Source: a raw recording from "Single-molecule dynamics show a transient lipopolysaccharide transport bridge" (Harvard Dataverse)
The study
The authors label one subunit at a time (LptA, B, C, D or E) of the machine that carries LPS from the inner to the outer membrane of bacteria (inferred to be live Escherichia coli) and film it by TIRF, which lights only the side of each cell next to the coverslip.

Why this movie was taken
It is one of many recordings made to compare LptB movement with and without arabinose induction of LptC(G153R), a mutant with disrupted binding to LptA. Here it is induced, according to the file name (concentration unknown). Yellow to white: labelled LptB, the cytoplasmic ATPase of the inner-membrane complex (tag and exact dye unknown). Blue: cell bodies from one phase-contrast still taken about 29 s earlier and repeated in every frame, so it cannot show change and may be offset. 150 frames, 0.10 s apart, 0 to 15.2 s, from a 51 s recording; no stimulus during it. Cropped 30.7 µm square, 0.080 µm per pixel, smoothed, background subtracted, fixed contrast; no bleach or drift correction. Spots may vanish by bleaching, blinking or leaving the lit zone; some may be dye stuck to the glass.

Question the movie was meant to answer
How do LptB spots behave in cells induced for LptC(G153R): do they move or stay in place, and how long do they last?

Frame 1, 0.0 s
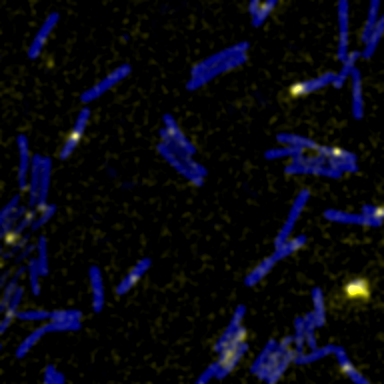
These rod-shaped cells, presumably live E. coli, must keep sending lipopolysaccharide from the inner membrane, where its synthesis is completed, to the outer membrane. From other work, two LptB subunits on the cytoplasmic face burn ATP to drive LptF and LptG, which lift LPS out of the membrane and pass it to LptC. LptC, LptA and LptD then join into a protein bridge across the periplasm, and LptD with LptE inserts LPS into the outer leaflet. A bridged complex should be tethered to the sluggish outer membrane, whereas an unbridged one should be freer to drift in the inner membrane. Induced LptC(G153R), which binds LptA poorly, tests that link, with LptB motion as the readout. Native LptC may still be present, so some bridges could persist.

At the start, labelled LptB is sparse: many cells show no distinct spot, while a few carry a compact one, such as near the middle of an isolated rod or within a side-by-side group. Fainter haze in the lower clusters could be LptB moving during the exposure, out-of-focus label or autofluorescence. The very bright patch outside any cell is probably stuck dye or debris, and the intense signal at one cell's tip may be an aggregate. One frame cannot yet separate tethered from mobile LptB.

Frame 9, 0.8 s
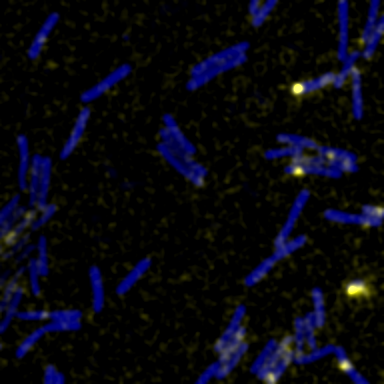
LptB shows two behaviours already: some molecules hold their place over several frames, while others shift or give only fainter, changing signal. In the chained cell, LptB stays within roughly 0.3 µm throughout. In the crowded group, a new LptB spot appears along one edge at about 0.4 s and is still close to that place at 0.8 s. LptB drifting freely in the inner membrane would probably have wandered further or blurred, so these molecules look confined, perhaps in complexes still bridged through native LptC. The newcomer may be a mobile LptB that was captured, but recovery from a dark state or entry into the lit zone would look the same.

The isolated rod's mid-cell LptB fades almost in place by about 0.5 s, which suits bleaching or blinking, although release into fast diffusion is possible. Another LptB in the crowded group is lost by 0.2 s, returns close by at 0.3 s, then shifts about 0.5 µm along the group as it dims by 0.8 s, as a complex sliding slowly in the inner membrane would. Its first disappearance shows that loss of signal alone cannot be read as unbinding. In the lower clusters, faint LptB signal rearranges between frames, consistent with a mobile pool.

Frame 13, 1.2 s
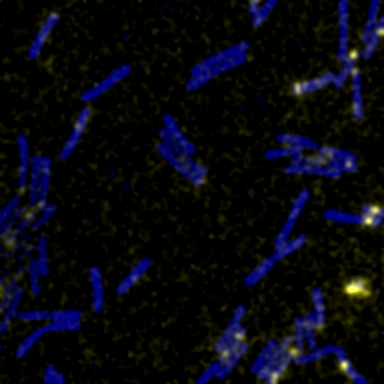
LptB molecules that hold still can disappear abruptly. The LptB at the edge of the crowded group stays at one place through 1.0 s and is gone at 1.1 s, after roughly 0.7 s of visibility. No distinct spot wanders away from it, so bleaching or blinking fits, although a molecule released into fast diffusion would blur out just as quickly. At the group's other end, LptB sharpens at 1.0 s, stays put and is dimming by 1.2 s, perhaps a brief pause of a mobile complex.

The intense polar signal falls over about two frames and leaves a weaker remnant, which suggests several labelled LptB molecules there, losing their dyes one after another or partly dispersing. LptB in the chained cell dims at 1.0 s, then recovers in place, so it has now remained confined for 1.2 s. Such longer stays are compatible with residual LptA-bound bridges, but cannot prove them: clustering or immobile dye would also keep signal in place.

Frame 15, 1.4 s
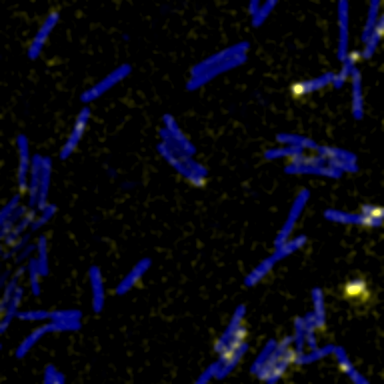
LptB at one cell's pole comes back: from its weak state at 1.2 s, the signal is bright again at 1.3 s and compact at the same tip at 1.4 s. If this is the pole that dimmed earlier, permanent dye loss alone cannot explain that drop; blinking, or LptB leaving and returning, fits better. Haze along this cell's body is still high at 1.3 s, when the tip is already bright, and drops only at 1.4 s. That order gives little support to LptB being drawn from the cell body into the pole, so blinking at the pole is the simpler reading.

Of two neighbouring LptB spots in the cells at the field's edge, one dims in place while the other persists and brightens. In the lower cluster, compact LptB signals at 1.2 s give way to diffuse, rearranging signal, consistent with fast motion or blinking. LptB in the chained cell dims but stays within its small region, extending its confinement to 1.4 s. Confined and mobile-looking LptB therefore still coexist; neither reveals directly whether LptA is bound.

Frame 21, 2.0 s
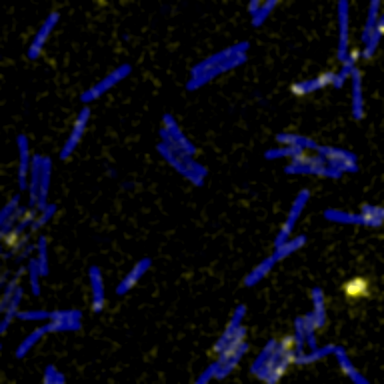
LptB keeps being held at particular sites, but most of these visible stays are short. At the side of a cell in the lower right group, LptB becomes distinct around 1.6 s, peaks at 1.7 s without moving and is gone by 2.0 s. At a short rod's pole it appears at 1.8 s and is already fading by 2.0 s. Both could be brief captures, though blinking or bleaching would also end them. LptB in the bent chain is lost by about 1.6 s, whereas LptB where several rods meet stays in place throughout.

The bright pole weakens from 1.8 s, and by 2.0 s LptB signal appears about 2 µm away in the same cell. A membrane complex could hardly cross that distance in one 0.1 s frame, so this is probably another molecule, or possibly LptB free in the cytoplasm. The field-edge pair dims nearly in place, without a visible track leaving, so dye loss remains as plausible as release.

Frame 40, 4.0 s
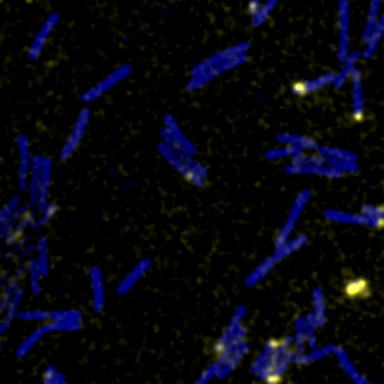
LptB is still being held at a few sites while most other visible stays end quickly, so with LptC(G153R) induced the movie still shows both confined and short-lived signal. In the lower right group, one LptB keeps within about 0.3 µm from 2.0 to 3.4 s, fading and recovering, which suits a tethered complex with blinking. It is weak at 3.7 s, and by 4.0 s bright LptB lies about 1 µm away. Release and recapture is possible, but in packed cells this is more likely another molecule.

The short isolated rod loses its LptB between 2.7 and 3.1 s, with no track leaving. LptB where several rods meet, previously steady, is also gone by 4.0 s. At the bright pole, LptB resolves at about 2.7 s into two sites, one at the tip and another about 0.7 µm inside it, so more than one labelled molecule is there; the tip is brightest again by 4.0 s. The neighbouring rod's pole dims and then brightens again, supporting blinking or turnover rather than permanent bleaching. In cells at the field's edge, one LptB slides about 0.7 µm between 2.3 and 3.5 s, seen in most frames, as expected for drift in the inner membrane. None of this reports LptA binding directly.

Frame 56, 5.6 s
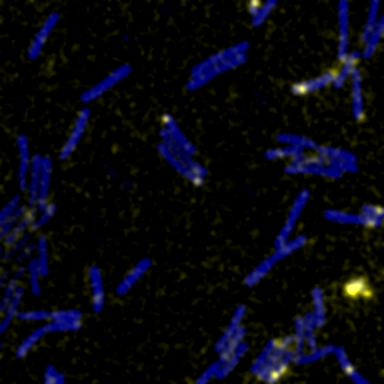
Some LptB is held at particular sites while other LptB moves slowly along its cell, so inducing LptC(G153R) has not given every LptB the same behaviour. At the field's upper edge, LptB stays within about 0.3 µm through 5.6 s. In the bent chain, LptB appears by 5.1 s and stays close to one place for at least 0.5 s, probably a capture or a dye leaving a dark state.

The bright-poled cell loses most of its polar LptB by 4.3 s and brightens there again by 5.3 s. A separate LptB appears meanwhile in the short diagonal rod beside that cell's inner end: it emerges at 4.2 s and slides roughly 0.6 µm up that rod by about 5.1 s, in view throughout. Such slow, continuous travel suits a complex in the inner membrane that is unbridged or loosely held. The next rod's pole also loses and regains signal in place.

In the central group, LptB slides about 0.6 µm toward the pole from 4.0 to 4.6 s, then dims; LptB is next distinct right at the pole at 5.6 s. The first part is real movement, but whether the later signal is the same molecule is uncertain.

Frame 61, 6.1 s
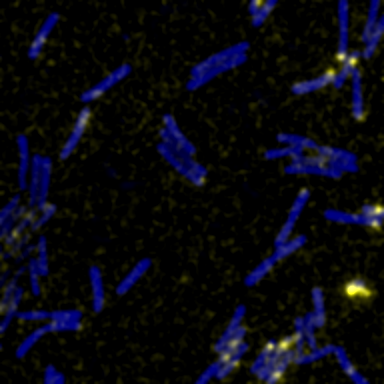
LptB now appears at a second site in the bright-poled cell. Its outer pole dims from 5.6 to 5.8 s, and by 6.1 s the strongest LptB lies near the opposite end. The inner-end LptB first rises at 5.7 s, weakens at 5.8 to 5.9 s while the pole is also weak, then recovers, so the two ends do not simply trade signal. No track crosses the cell and the signal between the ends hardly changes. Two separately blinking or captured groups of LptB would fit as well as a fast pool shared by both ends.

Other LptB stays put: where the rods meet, two neighbouring sites become distinct by 5.7 to 5.8 s and hold through 6.1 s, probably tethered or clustered molecules. In the bent chain, LptB dims by 6.1 s without leaving its site, after about 1 s in view; blinking, bleaching or release would each begin this way. In a short rod on the left, LptB appears near one pole at 5.8 s but is drawn out along the cell by 6.1 s, as expected for drift during the exposure or several molecules.

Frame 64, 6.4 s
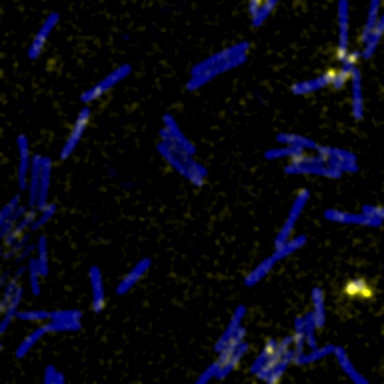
LptB stays end at different moments in different places, even though LptC(G153R) is induced throughout. In the field-edge cells, two LptB sites about 1 µm apart are bright through 6.2 s and both gone by 6.3 s. Where the rods meet, LptB stays in place through 6.4 s, so general focus loss cannot explain this. Coincident bleaching or blinking, or release into fast diffusion, could; no track leaves, and the faint LptB in the neighbouring rod at 6.4 s is nearly 3 µm away.

In the bent chain, LptB brightens again at the same site at 6.2 s, is almost lost at 6.3 s and gone by 6.4 s. It has been visible for about 1.2 s in all, with a probable blink, so a single dim frame does not mark the end of a stay. In the lower right group, one LptB site dims at 6.2 s and returns in place, while its neighbour is replaced by diffuse signal. Meanwhile LptB becomes visible at a short rod's pole by 6.2 s, and faintly at the free pole of a rod that meets another in a Y, perhaps new captures. Confined and short-lived LptB still coexist.

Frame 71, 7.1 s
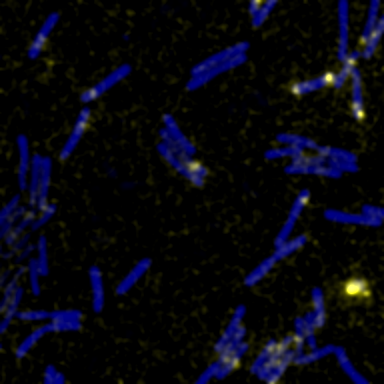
One LptB can now be followed as it moves. At the free pole of the rod that meets another in a Y, LptB brightens by 6.5 s and stays compact in every frame to 7.1 s while shifting about 0.6 µm toward mid-cell. That slow, steady progress suits a complex drifting in the inner membrane, perhaps one not bridged to the outer membrane, although a single short track cannot establish that.

By contrast, LptB in the central group appears by 6.5 s and holds nearly the same place through 7.1 s, as expected if tethered or clustered. The short rod's polar LptB, noted earlier as a possible capture, persists to 6.9 s and is gone by 7.0 s without a track leaving: release or dye loss.

In the bright-poled cell, signal falls at the inner end at 6.5 s and rises at the outer pole at 6.6 s, but both ends then brighten together to 6.8 s. Several labelled LptB molecules are therefore present, and their joint rise is easier to explain by separate blinking or capture at each end than by exchange between them.

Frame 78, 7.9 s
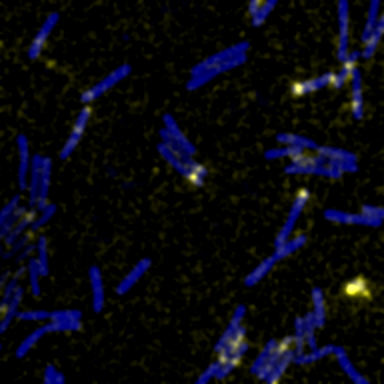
LptB moves along the inner membrane in several cells now, though slowly. On the Y-meeting rod it wanders back and forth near the pole: it stays about 0.6 µm inside the tip until 7.3 s, then returns to the tip by 7.9 s, having been visible since about 6.1 s. In the rod hanging from the place where several rods meet, bright LptB leaves its pole at 7.1 s and is about 0.9 µm farther along by 7.6 s, followed in every frame, then stops there. Where the rods meet, LptB begins to slide along the diagonal rod from 7.5 s, shifting about 0.4 µm. Such tracks suit unbridged or loosely held complexes, or complexes whose outer-membrane partners also creep.

In the bright-poled cell, LptB is strong at the inner end through 7.5 s, both ends are bright together at 7.6 s, and the outer pole is the stronger by 7.9 s. Changes at the two ends thus overlap, and separate blinking is at least as likely as a shared mobile pool.

In the central group, LptB is seen at two sites about 0.7 µm apart at 7.6 s, so the new signal nearer the pole is a second molecule rather than the first one drifting.

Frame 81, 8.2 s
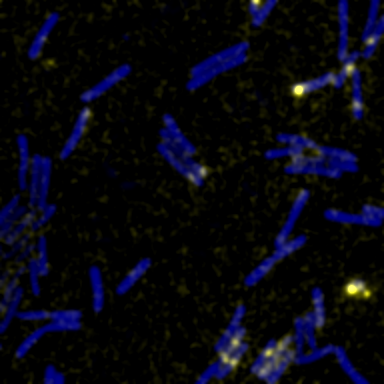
The LptB that had wandered near the Y-meeting rod's pole now drops out of view: it is still compact at the tip at 8.0 s, a faint remnant at 8.1 s and lost by 8.2 s, after about 1.9 s in view. No track moves down the cell, so dye loss or blinking fits, but release into fast diffusion would blur it just as quickly. A visible lifetime like this is therefore only a lower limit on how long LptB was held.

Elsewhere LptB becomes distinct as this one is lost. In one field-edge rod it emerges by 8.0 to 8.1 s and keeps its place, probably a capture or a dye leaving a dark state; at the upper edge it brightens in place. LptB where the rods meet continues its slow slide along the diagonal rod, about 0.3 µm further than at 7.9 s. The neighbouring rod's LptB, which had moved away from its pole, now stays where it stopped and fades by 8.2 s. In the central group, one LptB fades by 8.0 s while another about 0.9 µm away persists, as expected for separate molecules. Held and slowly moving LptB therefore continue side by side despite LptC(G153R) induction.

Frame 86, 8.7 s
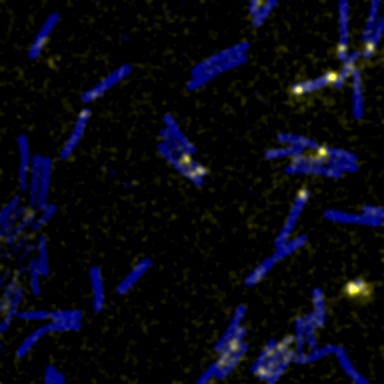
LptB in the diagonal rod where several rods meet has settled after its slide: it stays within about 0.2 µm from 8.2 to 8.5 s, brightens in place at 8.5 s, drops sharply by 8.6 s and is only faint at 8.7 s. The brief rise suggests a second labelled LptB or a blinking dye, so this site may hold more than one molecule. A compact LptB appears about 1.8 µm away at 8.6 s, but in another rod, so it is probably a separate molecule.

In the bright-poled cell, the outer pole weakens from 8.4 to 8.6 s as the inner end brightens, and both stay labelled at 8.7 s. This opposite change could come from a shared mobile pool, but separate blinking at two ends would often give the same pattern by chance.

LptB also becomes distinct in the crowded and central groups by 8.6 to 8.7 s, and at the tip of the Y-meeting rod it is visible again from 8.4 s at the place where it had been lost, as a blinking dye or a reused site would be. These could be captures or dyes recovering. Confined LptB sites thus turn over, but still form despite LptC(G153R) induction.

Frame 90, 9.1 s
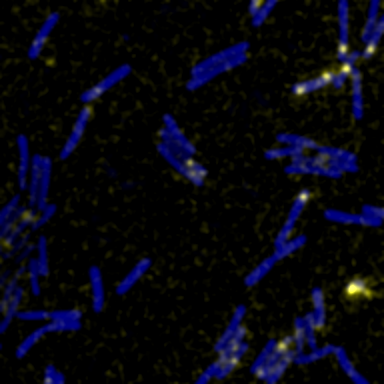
LptB at the edge of the crowded group leaves view in a single step: it stays compact and bright within about 0.2 µm from 8.7 to 8.9 s, then is gone at 9.0 s with no track leaving. So sudden an end from near full brightness suits one dye bleaching or blinking, although release into fast diffusion would look similar.

Where the rods meet, LptB is bright again at 8.8 s, at the same site, and holds to 9.1 s. Blinking, or quick replacement at a persistent binding site, fits. LptB at the Y-meeting rod's tip also stays confined, now for about 0.7 s. In a field-edge rod, by contrast, bright LptB creeps about 0.2 µm along the cell from 8.7 to 9.1 s, continuing a slide of roughly 0.6 µm since 8.2 s; this steady travel suits a complex moving in the inner membrane.

In the bright-poled cell, the inner end dims at 8.8 s, flares at 8.9 s and falls at 9.0 s without an opposite change at the outer pole. That weakens the shared-pool explanation and favours several separately blinking LptB molecules here.

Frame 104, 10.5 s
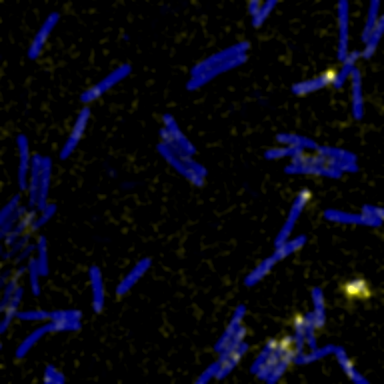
LptB in the bright-poled cell again changes unevenly at its two ends. The inner-end signal is nearly lost by 9.8 s while the outer pole stays bright; the inner end then flares at 10.0 to 10.1 s and stays strong to 10.5 s, while the outer pole fades more gradually. No track crosses the cell. A shared mobile pool remains possible, but a new inner-end LptB, or a dye leaving a dark state, together with gradual dye loss at the outer pole, would fit equally well.

LptB where the rods meet weakens and recovers, then is lost by 10.2 s. The LptB sliding along the field-edge rod is in view to 10.2 s and lost at 10.3 s, having moved about 1 µm in all since 8.0 s, and a third site nearby is gone by 10.5 s. LptB at the Y-meeting rod's tip stays within about 0.5 µm, now for roughly 2.1 s, so general focus loss is unlikely; bleaching, blinking or release would fit the losses. In the lower right group, LptB appears at 9.9 s and holds its place to 10.5 s, perhaps a new capture. Long stays therefore remain possible with LptC(G153R) induced, but whether they reflect LptA-bound bridges is still unknown.

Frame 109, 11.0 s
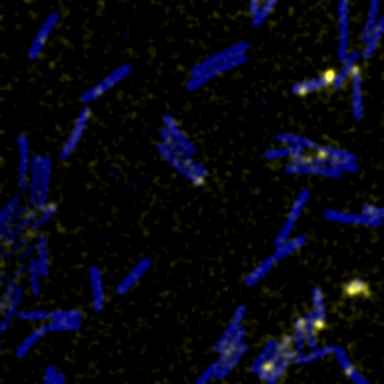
LptB that had stayed near the Y-meeting rod's tip since about 8.4 s now ends its visible stay: still bright at 10.5 s, it weakens from 10.6 s, leaves only a trace by 10.8 s and is lost by 11.0 s, with no track down the cell. This fade over several frames is less like one dye bleaching in a single step; partial blinking, slipping out of the lit zone, or several dyes lost in turn would fit.

In the lower right group, haze along one short rod gives way to compact LptB at its lower end by 10.9 to 11.0 s, perhaps mobile LptB being held there. LptB on the rod about 1.6 µm away dims first but is still visible at 11.0 s, and it lies in a different cell, so these are separate molecules. At the central group's pole, LptB emerges by 10.7 s and holds its place. In the crowded group, LptB becomes visible by 10.9 s at the site where an earlier one vanished at 9.0 s.

In the bright-poled cell, the outer end strengthens by 10.8 s while the inner end stays bright, so a simple exchange between ends loses weight again.

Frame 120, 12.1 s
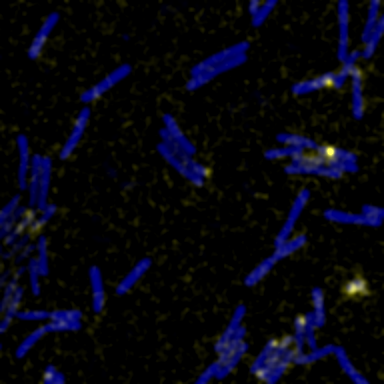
Slow-moving LptB can now be followed in the crowded group. It brightens by 11.4 s and stays compact to 12.1 s while shifting about 0.5 µm along the rods, too little for free cytoplasmic diffusion. This suits an inner-membrane complex that is unbridged or loosely held, although overlapping molecules could mimic such a shift.

In the rod beside the bright-poled cell, LptB emerges at 11.4 s, is bright at one site at 11.6 and 11.7 s, and is lost by 11.9 s: a brief capture or a blinking dye. That rod's upper pole is still labelled at 11.6 s, so these are probably separate molecules.

In the bright-poled cell, both ends weaken together by 11.4 s, and only one recovers clearly. Bleaching or independent blinking explains this better than exchange between ends.

In the lower right group, the LptB I suggested was being held at a short rod's end does keep its place for about 1 s, then is lost by 12.1 s. Confined, slowly moving and brief LptB signals thus coexist.

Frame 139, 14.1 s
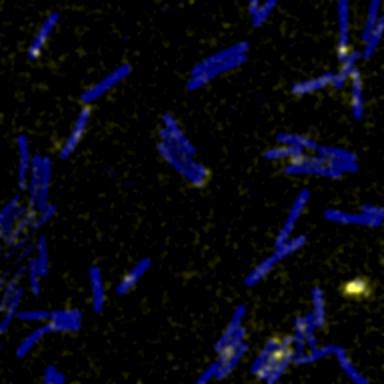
LptB in the crowded group goes on wandering slowly. It dims to a faint spot at 12.4 to 12.5 s, is bright again by 12.8 s, drifts back by about 0.5 µm to 13.7 s, and is gone at 14.1 s. The to-and-fro suits a complex diffusing within a limited stretch of inner membrane, and the dimming shows its dye can blink or partly leave the lit zone without the track being lost. A second LptB flashes about 0.6 µm away at 13.5 s only. The patch outside any cell also flares, so brightness can recover without LptB being captured.

Where the rods meet, LptB near the lower rod's free end slides about 0.6 µm away from that end between 12.4 and 13.9 s and is weaker by 14.1 s, another slow traveller. LptB at the upper rod's inner end is held from about 12.9 s onward, as is mid-cell LptB in a short isolated rod, with dim frames. In that rod's neighbour, polar LptB lasts from 12.3 to 13.3 s.

Stays of a second or more therefore still begin with LptC(G153R) induced, some nearly fixed and some drifting; tethering or clustering probably holds the fixed ones, with residual LptA-bound bridges one unproven possibility.

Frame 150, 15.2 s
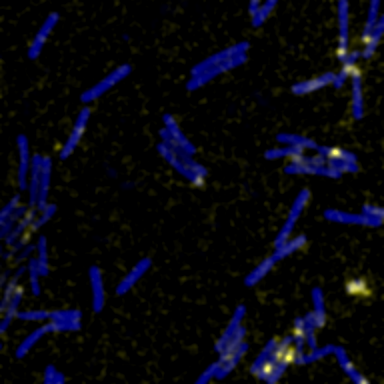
LptB is still being held at particular sites as the movie ends, so with LptC(G153R) induced, visible stays of about half a second or more keep forming. In the crowded group, LptB is visible again at 14.2 to 14.5 s, fades at 14.6 s, then brightens to 15.2 s about 0.4 µm farther along, so it probably blinks while it creeps. In a neighbouring field-edge rod, LptB also holds from 14.6 s. The lower right group now lights up: about four compact LptB spots are visible at once from roughly 14.4 s, where earlier there were usually one or two. One near a cell end stays within about 0.3 µm from 14.3 s, while others dim and return in place. New captures or dyes leaving dark states would both do this.

Other stays end: mid-cell LptB in the short isolated rod and polar LptB in the upper left rod fade by about 14.5 to 14.7 s, leaving no track.

Overall, LptB shows nearly fixed, slowly drifting, brief and diffuse signals. The mutant has not visibly freed all of it, but measuring any shift needs uninduced cells and bleaching correction.

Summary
From other work, LptB burns ATP to power LPS extraction from the inner membrane, and an LptC–LptA–LptD bridge carries LPS to the outer membrane. A bridged complex should move little; one unable to join LptA should drift more freely. Similarly, linking the inner-membrane protein TolA to an outer-membrane protein slowed it to outer-membrane speeds [PMC5852019].

With LptC(G153R) induced, LptB showed compact spots, brief appearances and shifting haze throughout. Visible stays lasted about 0.7 s at the crowded group's edge (to 1.0 s), 1.9 s at the pole of a rod meeting another in a Y (6.1–8.0 s, wandering about 0.6 µm) and over 2 s at that same tip (8.4–10.8 s). Several longer stays were slow journeys: about 0.9 µm away from a pole (7.1–7.6 s), 1 µm along a field-edge rod (8.0–10.2 s), and a 1 µm net to-and-fro creep in the crowded group (10.8–15.2 s, with blinks). Most stays ended without a track leaving, some abruptly (9.0 s). Several sites regained LptB in place (8.7–8.8 s), and new LptB was still appearing at 14.4–15.2 s. The mutant had not visibly freed all LptB, perhaps because native LptC persists, but clustering could also hold it.

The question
Partly answered. LptB spots were slow rather than fixed. Those followed for eight or more frames shifted by about 0.3 µm over 0.5 s, against 0.1 µm for immobile spots taken as stuck dye, an apparent diffusion of roughly 0.04 µm²/s. Spots seen for at least 0.3 s lasted about 1 s on average, a few over 2 s; the haze may be faster LptB blurred during exposure, so spot counts favour slow molecules. Bleaching, blinking and loss from the lit zone make these visible times, not binding lifetimes. Measured the same way, two other induced movies and two uninduced ones gave similar slow motion (roughly 0.03–0.06 µm²/s), and stays were not shorter with induction. With so few chosen fields of unequal brightness, this neither shows nor excludes an effect of LptC(G153R). Small range alone does not prove a bridge: the inner-membrane protein TonB stays within about 0.3 µm in other work [PMC5147803]. The movie never reports LptA binding directly.

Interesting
1. LptB occupied nearly the same place in the crowded group at 0.0 and 15.2 s, but the later one arrived by creeping about 1 µm from where LptB had vanished at 9.0 s and reappeared at 10.8 s. So the match need not mean a reused bridge site; a complex roaming one stretch of membrane would do it. Low confidence that it is one molecule. Two-colour imaging with LptD, and fixed-cell blinking controls, would test it.

2. In the bright-poled cell, LptB signal changed at both ends, sometimes in opposite directions (7.5–7.9 s), sometimes together (6.6–6.8 s), and across the movie the ends were no more opposed than chance. Separately blinking polar clusters therefore fit best, though a fast cytoplasmic pool or a damaged cell is not excluded. Faster imaging, photobleaching one pole, and viability and full-length-fusion checks would help.

3. Some cells showed LptB repeatedly while others, including a bundle of long rods, showed almost none and also had little haze. Labelling or illumination may differ; mutant dose might too, since the arabinose system can switch on all-or-none in single cells [PMC3935871]. Very uncertain. A reporter of mutant expression, compared with LptB mobility cell by cell, would test it.

